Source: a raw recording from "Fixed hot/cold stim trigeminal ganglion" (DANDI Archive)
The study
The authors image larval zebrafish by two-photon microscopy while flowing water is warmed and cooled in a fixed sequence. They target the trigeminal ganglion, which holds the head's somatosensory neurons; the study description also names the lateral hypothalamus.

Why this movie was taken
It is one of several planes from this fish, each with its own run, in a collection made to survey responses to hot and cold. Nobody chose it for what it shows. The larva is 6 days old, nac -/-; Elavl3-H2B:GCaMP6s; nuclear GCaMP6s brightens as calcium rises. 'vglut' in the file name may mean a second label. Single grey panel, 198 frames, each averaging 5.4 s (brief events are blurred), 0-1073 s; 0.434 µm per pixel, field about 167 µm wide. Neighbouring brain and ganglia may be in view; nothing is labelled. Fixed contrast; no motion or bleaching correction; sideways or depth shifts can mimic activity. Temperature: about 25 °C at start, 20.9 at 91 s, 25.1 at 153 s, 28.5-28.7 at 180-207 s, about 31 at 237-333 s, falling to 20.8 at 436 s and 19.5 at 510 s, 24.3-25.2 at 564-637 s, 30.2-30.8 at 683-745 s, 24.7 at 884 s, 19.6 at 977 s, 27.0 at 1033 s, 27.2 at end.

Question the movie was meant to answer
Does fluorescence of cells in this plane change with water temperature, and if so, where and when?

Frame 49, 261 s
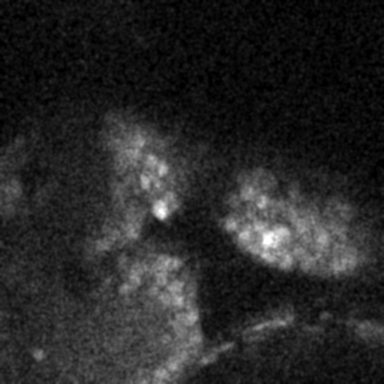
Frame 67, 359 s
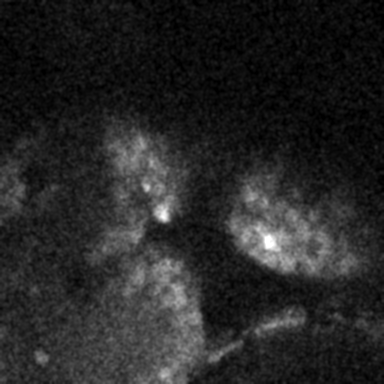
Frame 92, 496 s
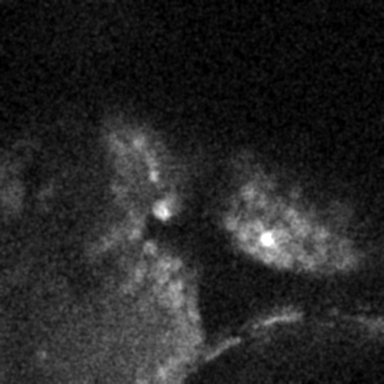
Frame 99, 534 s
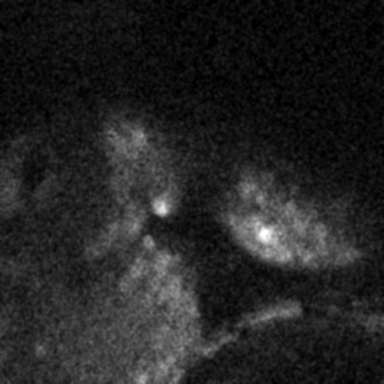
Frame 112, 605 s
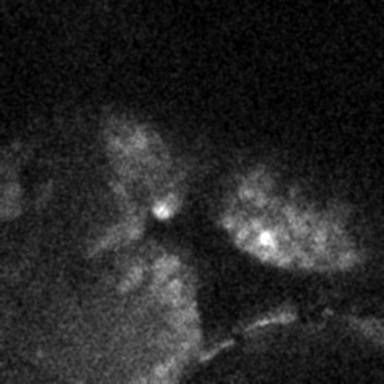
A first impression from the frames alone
One restricted ganglion ensemble flares repeatedly, only in warm or warming water. Seen: at 708 s the touching cell goes from inconspicuous (703 s) to as bright as its neighbour while a rear cell and the rear edge light up; by 735 s this has gone. The notes place weaker versions at 223, 277, 659, 724, 991 and 1073 s, with none between about 340 and 980 s in cold or deep cooling. Established: heat opens zebrafish TRPV1 above about 25 °C and drives swimming. Inference: warmth may set how likely a shared burst is without setting its level. Alternatives are heat-evoked movement or touch recruiting many sensory cells, or the rear half being a different ganglion (anterior lateral line) with its own swim-linked activity.

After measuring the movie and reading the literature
Sensory cells fire together, mostly in warmed water
In young zebrafish, a patch of neighbouring sensory neurons in the head repeatedly lit up together in brief bursts, mostly in warm or rewarming water and only rarely in cold water, though whether warmth or the fish's own movement triggers the bursts was not tested.

The cause is untested: nothing here records the tail or jaw, no fish was paralysed, and no marker names the ganglion. What can be shown is the group firing.

At 708 s the cell beside the brightest one more than doubles for one 5.4-s frame, and a cell at the right-hand end rises over threefold, while brain and bright neighbour stay level. The same cells return: r 0.74, and 0.70 in hot water without the two biggest events. To avoid choosing cells by their events, I picked groups in one half of each movie and tested them in the other. Four of six movies, from two of three fish, pass in both halves, also within hot frames; fish 83 and the deepest plane do not clearly pass.

Could processing have made this? Thirteen raw frames are averaged, so 'together' means within 5.4 s, and finer order is lost; slow nuclear calcium adds to this. Averaging alone would not make separate cells repeat together, since the shift controls share it. Uncorrected motion is a real concern: mismatch is raised at some events, but repeated one-frame rises beside unchanged neighbours argue against motion as the whole cause.

Temperature: 31 of 40 onsets in the four clear movies fall above 27 °C and 2 of 40 below 24 °C. In fish 47 all seven mid-range onsets follow cold rather than heat. The reader's 'only' is too strong: the largest population event here starts at 20 °C as rewarming begins, and fish 45 has one at 21.3 °C during cooling. The main movie alone is weak, with five hot onsets of six by the group measure. Pooled over fish 47, the hot excess has p 0.002-0.03 if planes are shifted independently but only 0.04-0.11 with a common shift.

Movement is the leading inference. Brain-only displacement tends to be larger at events in fish 47 (p 0.055, 0.01, 0.049), and large jumps are rare in the cold. But fish 45 shows no excess, and within hot water no movie does. So a shared intrinsic or efferent drive is a serious rival. Direct heat sensing fits less well, because bursts are brief on long plateaus and do not recur at fixed stimulus times.

The nearest paper opened reports strong spontaneous trigeminal peaks of unknown source in paralysed larvae (PMC10423815). The co-firing group and its link to warmth are what I did not find in print; the likeliest earlier source could not be opened. Recording tail and jaw, then repeating under paralysis with a ganglion marker, is the deciding test.

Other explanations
1. Shared intrinsic or efferent drive, made likelier by warmth, without movement: about 30%. FOR: no motion excess within hot water; strong spontaneous trigeminal peaks in bungarotoxin-treated larvae, source unknown (PMC10423815). AGAINST: the passages read there report no group synchrony or temperature link; displacement is raised at events over all temperatures in fish 47.
2. Direct warmth or heat receptor firing (TRPV1-like): about 12%. FOR: 31 of 40 onsets hot; mid-range onsets only after cold, 7 of 7 in fish 47, as a warming-rate sensor might show. AGAINST: brief bursts on long plateaus, not time-locked between planes; bursts at 20.2, 22.8 and, in fish 45, 21.3 °C while cooling.
3. Depth or sideways shift as the whole cause: about 4%. FOR: focus drifts on temperature ramps; eye/membrane mismatch is higher at events in main and plane 2 (p 0.002, 0.03) and brain mismatch in planes 1, 2 and 4 (p 0.009, 0.03, 0.01); frame 123 coincides with a dip. AGAINST: one-frame rises in repeated cells with neighbours unchanged.
4. The active end is another ganglion, such as the anterior lateral line, with its own drive: about 9%. FOR: no marker; compact group. AGAINST: in planes 1 and 2 the group is mainly the end of the large cluster, not the separate upper row.

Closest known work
NEAREST OPENED: PMC10423815 (passages), two-photon imaging of zebrafish head sensory ganglia. SAME: strong spontaneous calcium peaks in trigeminal neurons, source called unclear. DIFFERS: 4 dpf, paralysed, touch/sound/flow, no temperature series; passages read describe no regional co-firing. LEFT AS NEW: co-firing of a compact group, and its excess in warm water or after cold.
PMC9522796 (opened): neonatal mouse trigeminal ganglion, ex vivo; a small percentage of nearby neurons correlated, most unsynchronised; no temperature link. So local correlation in such a ganglion is not new in itself.
PMC5868122 (opened): dopaminergic fibres to the zebrafish trigeminal ganglion, related neurons active in fictive swimming; anatomy only, a possible route for shared drive.
PMC5499942 (opened): mechanosensory feedback speeds swimming; no ganglion bursts in the passages read.
PMC12633415 (opened): trpa1b+ trigeminal neurons respond above 37 °C in paralysed larvae; hotter, sparse labelling.
PMC5985529 (Haesemeyer 2018, heat-evoked swimming): NOT readable; a likely place for an earlier report.

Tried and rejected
Depth/drift as the main cause: rejected, though mismatch measures are raised at some events. A 16-s rhythm in the first hot hold (touching-cell autocorrelation 0.41, 0.36 at lags 3 and 6) did not repeat in the second (0.17, 0.07), so not claimed. Stimulus-time locking across planes: not found. Field-wide brain burst: 0-13 of about 290-570 high-correlation pixels lie left of x = 180 in clear movies; a few isolated cells there join in planes 1 and 2. The first registration included flaring cells, so brain-only registration is preferred (a check failed on a software argument). The automatic group for plane 5 in a check was one unrelated cell, and event-picked groups in a check were circular; both are superseded by the split-half test.

